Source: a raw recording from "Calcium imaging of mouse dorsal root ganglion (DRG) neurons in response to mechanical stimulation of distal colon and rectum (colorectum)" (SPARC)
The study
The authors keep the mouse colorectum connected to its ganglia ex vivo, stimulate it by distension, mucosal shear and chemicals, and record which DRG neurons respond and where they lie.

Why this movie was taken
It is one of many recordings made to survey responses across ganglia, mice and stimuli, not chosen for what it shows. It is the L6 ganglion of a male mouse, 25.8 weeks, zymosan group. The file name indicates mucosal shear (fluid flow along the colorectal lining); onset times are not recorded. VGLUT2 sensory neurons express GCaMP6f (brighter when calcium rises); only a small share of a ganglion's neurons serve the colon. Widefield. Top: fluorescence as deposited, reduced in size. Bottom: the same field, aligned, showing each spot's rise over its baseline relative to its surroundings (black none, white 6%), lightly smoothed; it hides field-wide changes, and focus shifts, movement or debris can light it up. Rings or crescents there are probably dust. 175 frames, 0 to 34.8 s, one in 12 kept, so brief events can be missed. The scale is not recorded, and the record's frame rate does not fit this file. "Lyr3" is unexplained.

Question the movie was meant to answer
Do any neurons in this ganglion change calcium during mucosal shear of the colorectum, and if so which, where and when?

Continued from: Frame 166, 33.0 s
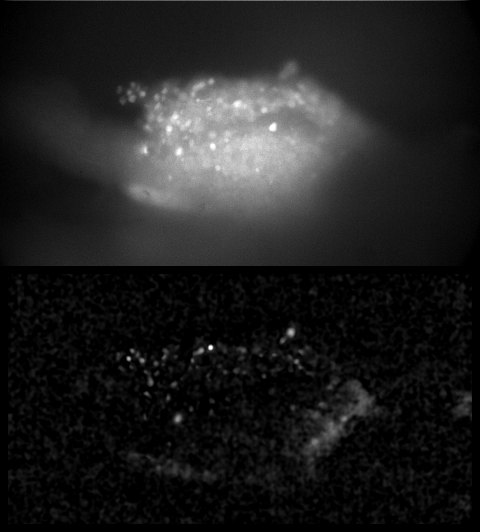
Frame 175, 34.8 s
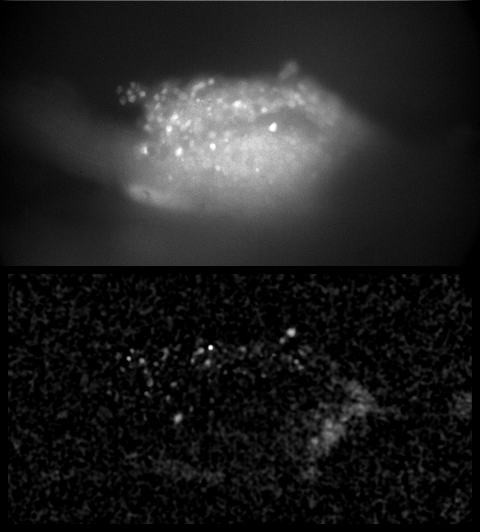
One small neuron next to the bright marginal soma raises its calcium just before the recording ends, the clearest of its transients because the ganglion is now at rest. Its soma is not distinct at 33.6 s, appears by about 34.2 s, peaks at 34.6 s and has begun to fade by 34.8 s. Its direct fluorescence rises by about 10%, while the adjacent marginal soma stays in place and nearly constant, so movement does not explain it. A short burst of spikes would produce this course, although most of the decay is not recorded.

It is the same neuron that rose at 10.0, 12.6, 18.8, 25.4 and 26.8 s, since the spot occupies the same place each time. This rise comes more than 6 s after the quivering stopped, so if that marked the end of flow, at least this burst was not driven by ongoing shear. Spontaneous firing or after-discharge could explain it.

The outline along the opposite margin fades and the taper band becomes patchier, probably through slight creep and a grainier last frame. No other neuron shows a convincing response here.

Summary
Colorectal afferents have their somata in this L6 ganglion. Flow over the mucosa can open mechanosensitive channels in their endings, and spikes invading the soma admit calcium, which GCaMP6f reports.

Movement dominates the recording but has a clear structure. The ganglion is still until about 5.4 s, quivers from 5.6 to 28.2 s, and then rests. Within that window it shifts at 6.6 s, recovers, moves away from about 12 s, lies displaced until 23 s, and makes a second excursion from 25.4 s that ends in a snap-back at 28.2 s. Dark discs with bright rims are defocused or shifted somata, not inhibited neurons.

Two neurons stand out. A small one just inside the bright marginal soma fires repeatedly, peaking at 10.0, 12.6, 18.8, 25.0-25.4, 26.8 and 34.6 s, with rises of about 4-10%. Another, at the inner edge of the tapering-end band, brightens slowly from 7.6 s, peaks at about 10 s and fades by about 14 s.

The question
Yes, at least one neuron changes calcium, and a second probably does. The quivering probably marks flow: two other shear recordings of this ganglion quiver over a similar period, with neurons that switch on at 5-6 s and off near 28 s, while a distension recording stays still.

The band-edge neuron is the better shear candidate. It starts about 2 s after the quivering, keeps a lead over its neighbours at matched tissue positions, and lies where a neuron stays on throughout the flow period in both other shear recordings. Here displacement may hide the rest of its response.

The marginal neuron is silent for the first 9.6 s, and five of its six episodes fall within the quivering, but the last comes over 6 s after it stops. The link to shear is therefore open. Other weak or defocused responses could be missed, especially from 12 to 28 s.

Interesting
1. The marginal neuron also fires in bursts in a distension recording of this ganglion, where the tissue hardly moves. It could be a muscular-mucosal afferent, the class that answers both stimuli and made up 18.4% of L6 colorectal afferents in an earlier study (PMC6513768), or a cell with ongoing firing, perhaps raised by zymosan. I am confident of its calcium rises, not of their cause. Compare its full-rate trace with logged flow and pressure, add no-flow periods, and block spikes with lidocaine.

2. The quivering starts and stops like a stimulus, and the last excursion reverses within 0.2 s. Flow probably tugs on the attached nerve, and tension is released when it stops. Gut contraction is a weaker explanation if the bath held nifedipine, as in that earlier study. Record flow and gut pressure together with the ganglion, and clamp the nerve to test the mechanical link.

3. Some neurons that respond strongly in the other shear recordings show no rise here. The somata in sharp focus differ between the recordings, so this movie probably samples another depth ("Lyr" may mean layer). Silence here need not mean silent neurons; imaging all depths during one stimulus would test it.

